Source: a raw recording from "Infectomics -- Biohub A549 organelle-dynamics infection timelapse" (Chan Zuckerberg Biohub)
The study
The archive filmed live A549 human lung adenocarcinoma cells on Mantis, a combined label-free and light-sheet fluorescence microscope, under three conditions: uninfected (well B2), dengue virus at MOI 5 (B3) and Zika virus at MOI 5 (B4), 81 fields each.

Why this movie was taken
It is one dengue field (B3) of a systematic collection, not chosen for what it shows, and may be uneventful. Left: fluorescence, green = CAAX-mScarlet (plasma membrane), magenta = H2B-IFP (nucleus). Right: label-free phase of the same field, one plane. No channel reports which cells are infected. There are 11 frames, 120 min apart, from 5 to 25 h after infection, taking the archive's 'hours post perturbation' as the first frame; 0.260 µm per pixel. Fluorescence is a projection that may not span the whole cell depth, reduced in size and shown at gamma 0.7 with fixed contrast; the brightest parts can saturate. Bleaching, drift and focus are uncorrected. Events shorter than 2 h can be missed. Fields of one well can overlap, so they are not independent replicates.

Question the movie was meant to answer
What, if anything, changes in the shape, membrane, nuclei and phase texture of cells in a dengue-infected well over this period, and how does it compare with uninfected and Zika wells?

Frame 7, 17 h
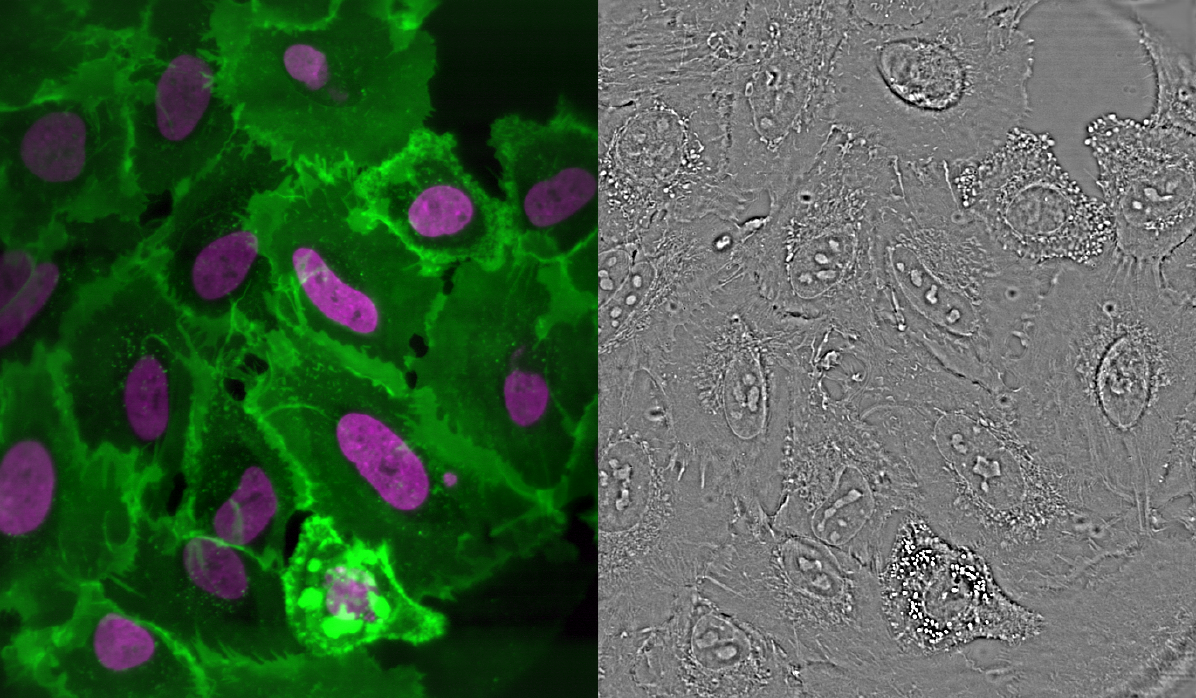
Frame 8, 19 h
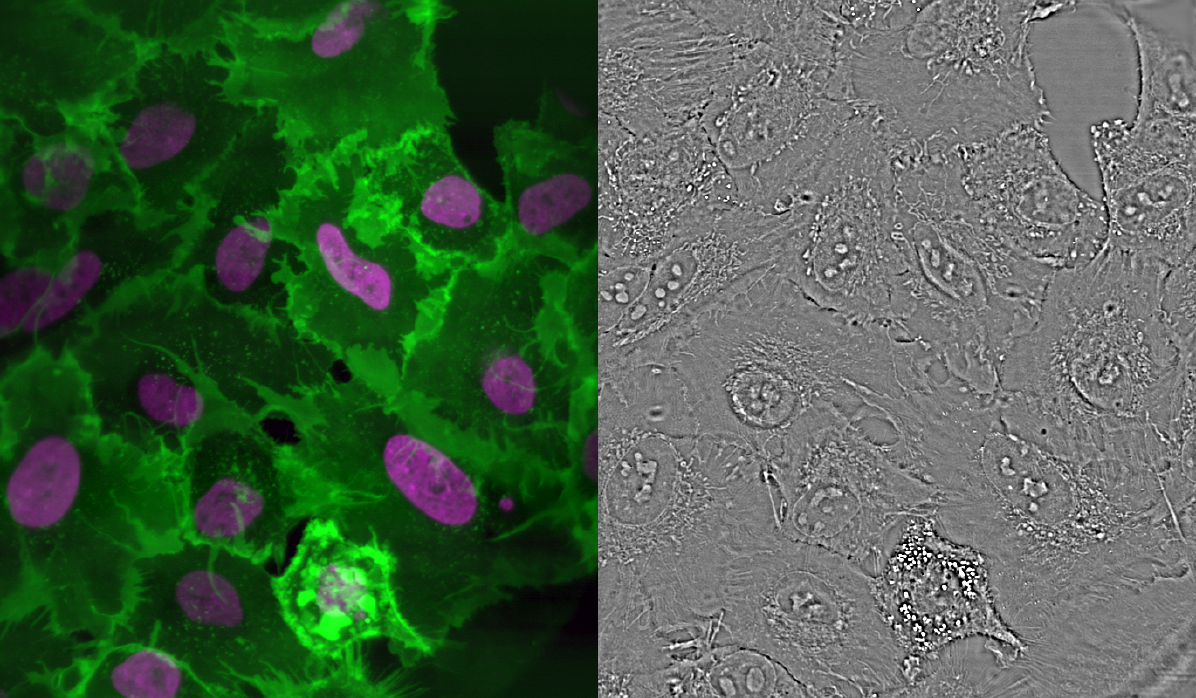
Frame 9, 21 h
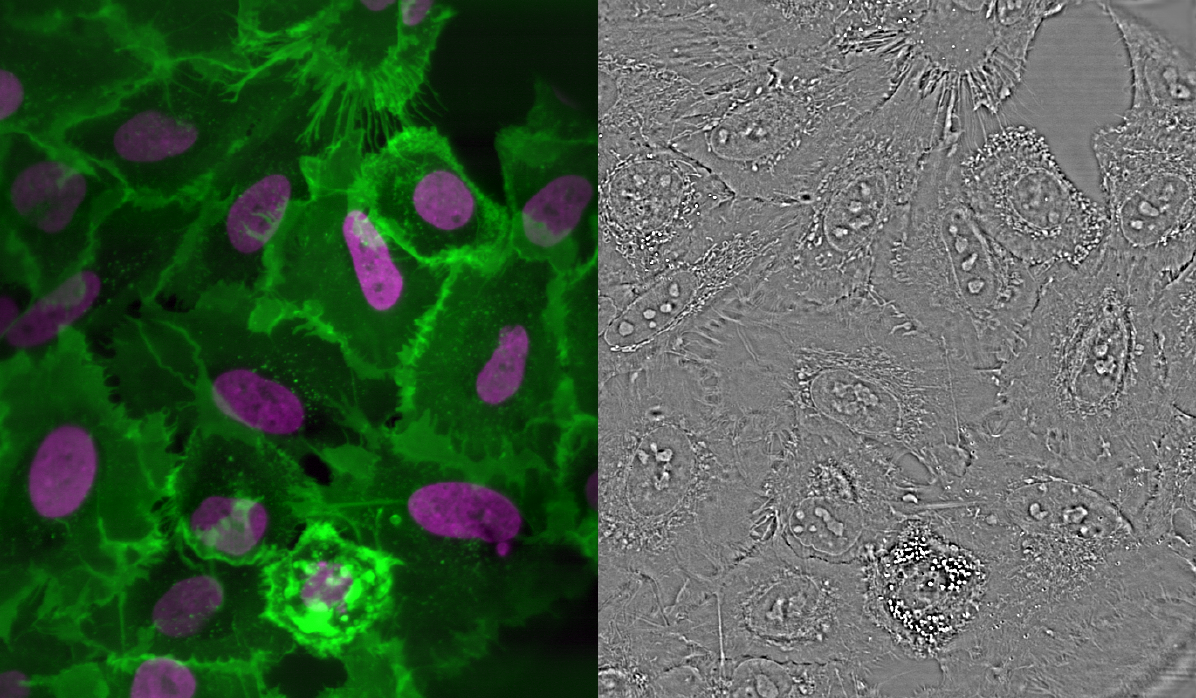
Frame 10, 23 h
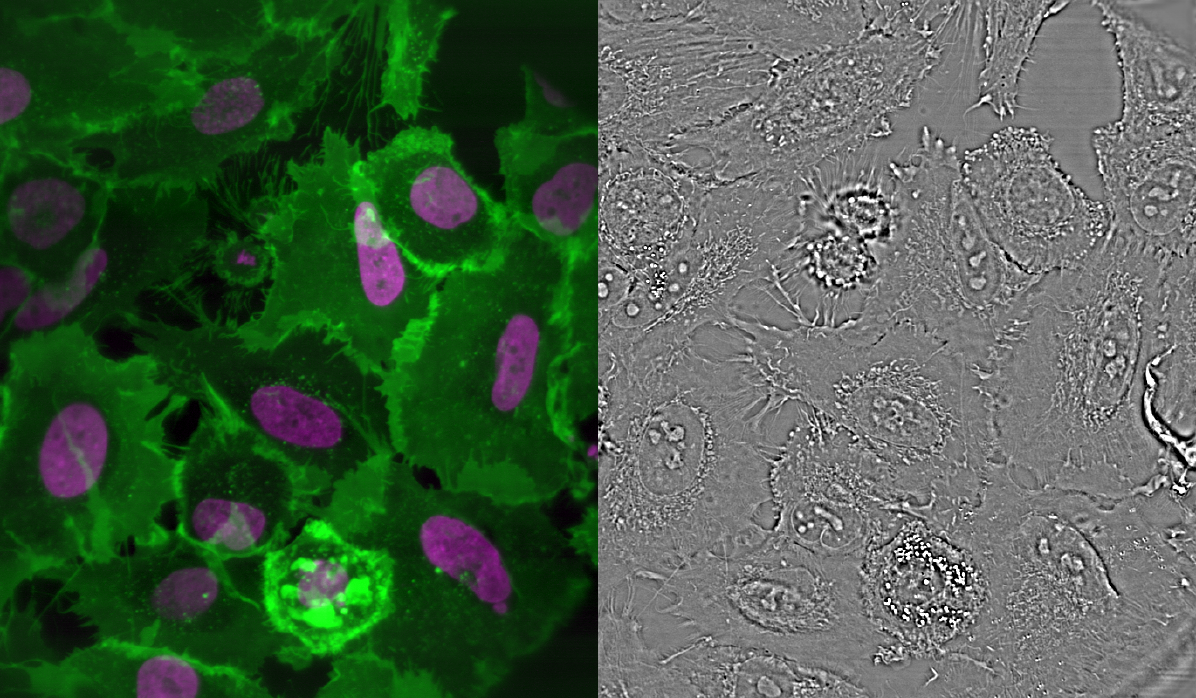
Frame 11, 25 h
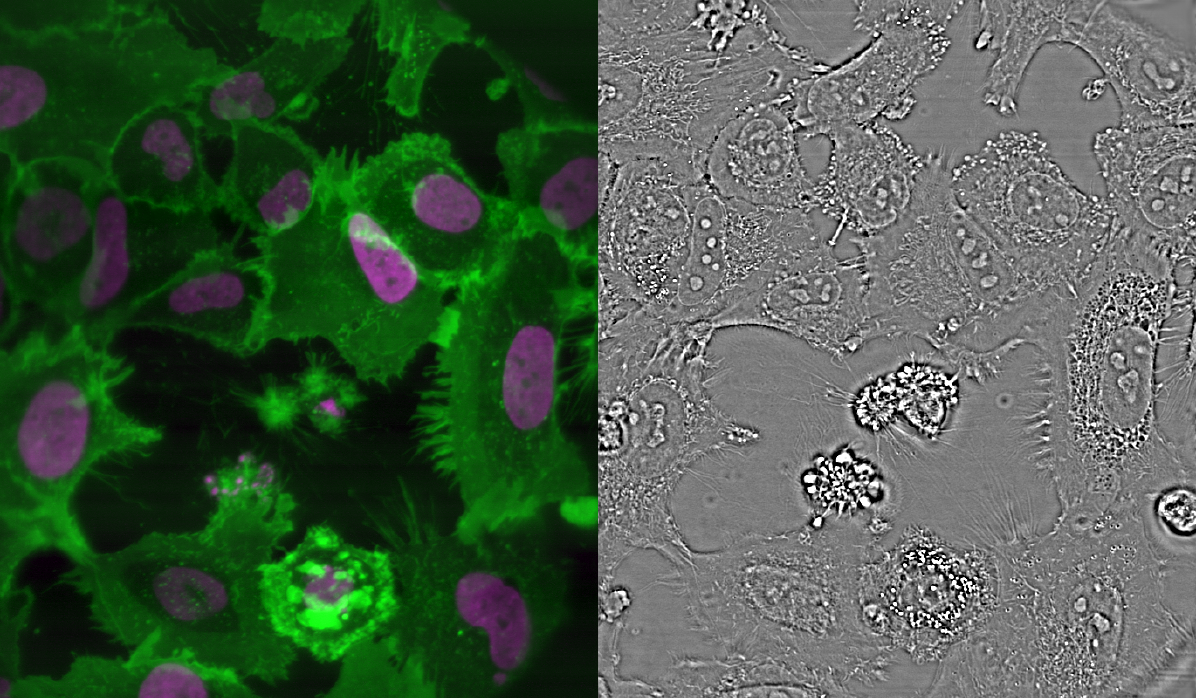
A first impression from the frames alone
Abrupt perinuclear vacuolation around an intact nucleus. Seen: at 23 h this cell has ordinary phase texture; at 25 h its perinuclear cytoplasm is packed with rounded structures while the H2B nucleus stays a smooth oval and the cell stays spread. Earlier notes found the lumens dark in phase. Known from the summary's sources: Zika causes paraptosis-like vacuolation and dengue activates the unfolded protein response in A549 cells. Inference: swollen ER or endosomes, arising within 2 h, late enough to fit replication. Macropinosomes, an osmotic response or lipid remain possible, and infection of this cell is unknown.

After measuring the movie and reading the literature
One cell in dengue well fills with bubbles
In a dengue-treated well, one still-spread cell became packed with small bubble-like spaces around its intact nucleus between the 23 h and 25 h pictures; one loosely similar cell was seen in each of two other dengue fields, but whether the virus caused it is untested.

What cannot be tested comes first. No channel shows infection, no marker names the organelle, and only six fields were opened. The automatic measures that could be run failed to separate dengue from other wells. Viral cause is therefore unproven.

What is seen is clear in one cell. Its perinuclear cytoplasm looks ordinary at 23 h and is a honeycomb of dark round lumens with bright walls at 25 h, around an intact nucleus in a spread cell. Very dark pixels in the perinuclear ring rise from 6.9 to 14.4%, but bright pixels rise alike, 8.8 to 14.5%, and the cell ranks only 22nd on this measure, below some uninfected nucleus-frames. The numbers confirm a texture change in this cell; the word vacuole rests on shape. Nuclear area rises 37%, but the nucleus had varied widely earlier, so swelling is not claimed.

Processing is unlikely to explain it. The phase panel is one plane, not a projection; nucleoli and neighbouring cells remain sharp, so averaging or whole-frame focus does not suffice. A single plane could miss earlier vacuoles at another depth, so the apparent onset within 2 h could partly be sampling. The fluorescence is a projection and could hide thin CAAX rims. Display contrast is fixed and can exaggerate small phase differences, but equally in all movies. The movie ends at this frame, so duration is unknown.

Looser matches occur in one cell of each of two other dengue fields: B3_004005 with larger polygonal vacuoles arising between 23 and 25 h, and B3_001004 with a cluster at 23 h and dark spots already at 17 h. No clear match was recognised in two uninfected fields or one Zika field. Three of three dengue fields against none of three is post hoc, unblinded and from one well each. Ambiguous dark spots occur in uninfected cells and dark granularity in a Zika cell.

A stress response with dilated ER, perhaps viral, is my best guess; nonspecific damage, macropinosomes, mitochondria and spontaneous vacuolation remain. Neither of two nearby dying cells showed vacuoles 2 h before, so paraptosis is not supported here.

The record has no paper. The nearest work opened is dengue-infected glioblastoma cells with vacuoles and enlarged ER by electron microscopy (PMC10476378), with Zika-vacuolated myoblasts (PMC7508361) and dengue-exposed vacuolated monocytes (PMC8121593). At most, the live timing in an A549 cell is new. Blinded counts over all 81 fields per well with viral antigen and ER and endosome markers would decide.

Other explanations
Cause (exclusive, with virus-associated 50%):
1. Stress, osmotic or membrane damage not specific to virus, about 30%. For: dying neighbours and new gap. Against: most cells around the gap are not vacuolated.
2. Rare spontaneous vacuolation, about 15%. For: an uninfected spread cell has dark spots and bright debris by its nucleus and an uninfected rounded cell has dark spots. Against: neither shows the walled honeycomb in a spread cell.
3. Imaging artefact, about 5%. Whole-frame phase SD rises 32.4 to 36.4 in frame 11. Against: confined to one cell, nucleoli sharp, neighbours normal.
Organelle (separate, exclusive): ER 45%; endosomes/macropinosomes 30% (for: round lucent vacuoles, free edge; against: no visible CAAX rims, not conclusive); mitochondria 15% (filaments no longer visible among lumens); lipid or other 10% (against lipid: lumens are dark while dense granules and nucleoli are bright, assuming usual contrast).

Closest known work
Nearest opened: PMC10476378 (passages): dengue-3 infected U251 glioblastoma cells, vacuolated, with hypertrophic ER by TEM. Same: dengue, vacuoles, human cell line. Differs: fixed, other cell type, read by its authors as apoptosis-compatible.
PMC7508361 (opened): Zika-infected myoblasts, paraptosis-like vacuolation and ER expansion by TEM at 48 h. Differs: virus, cell, time, fixed. It cites Monel et al. 2017 (PMC5470047, not opened) for Zika-induced massive vacuolation.
PMC8121593 (opened): vacuolated mononuclear cells 82.5% with dengue v 24.1% mock at 24 h in whole blood; mock cells vacuolate too. Differs: blood cells, fixed stain, TNF-linked.
PMC9640912 (opened): live dengue-infected U2OS, reporter signal from about 8 h and ER signal rise; passages read describe no vacuoles.
PMC2045667 (abstract only): dengue activates the UPR in A549. PMC9555206 (abstract only): Zika vacuoles in neural progenitors.
Left as new, at most: live label-free timing of one such event in an A549 cell of a dengue well, infection unverified.

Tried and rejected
Results against or not supporting the reading:
- Dark-blob density, strict lumen count and dark-minus-bright area: none separates wells; maxima overlap with uninfected and Zika fields. Strict-count field maxima in late frames: target movie 3.3% in frame 11, uninfected B2_006005 also 3.3%, Zika 2.9%. Dark-minus-bright score in the target fell, 9.6 to 6.9, from frame 10 to 11, where frame 10 includes the dark edge of the neighbouring object.
- Ring metric: target ranks 22nd; bright pixels rise as much as dark.
- A Zika cell at the lower right has transient dark-and-bright granularity at 19 h and 25 h; ambiguous, not counted.
- Uninfected rounded cell with dark spots, uninfected spread cell with dark spots; not counted, by eye.
- A rounded dengue-field cell with dark holes was also not counted.
- Vacuolation before death: not seen in the two dying cells examined.
Not done: blinded scoring, full field survey, z-stack, markers, inspection by eye of every early control frame.

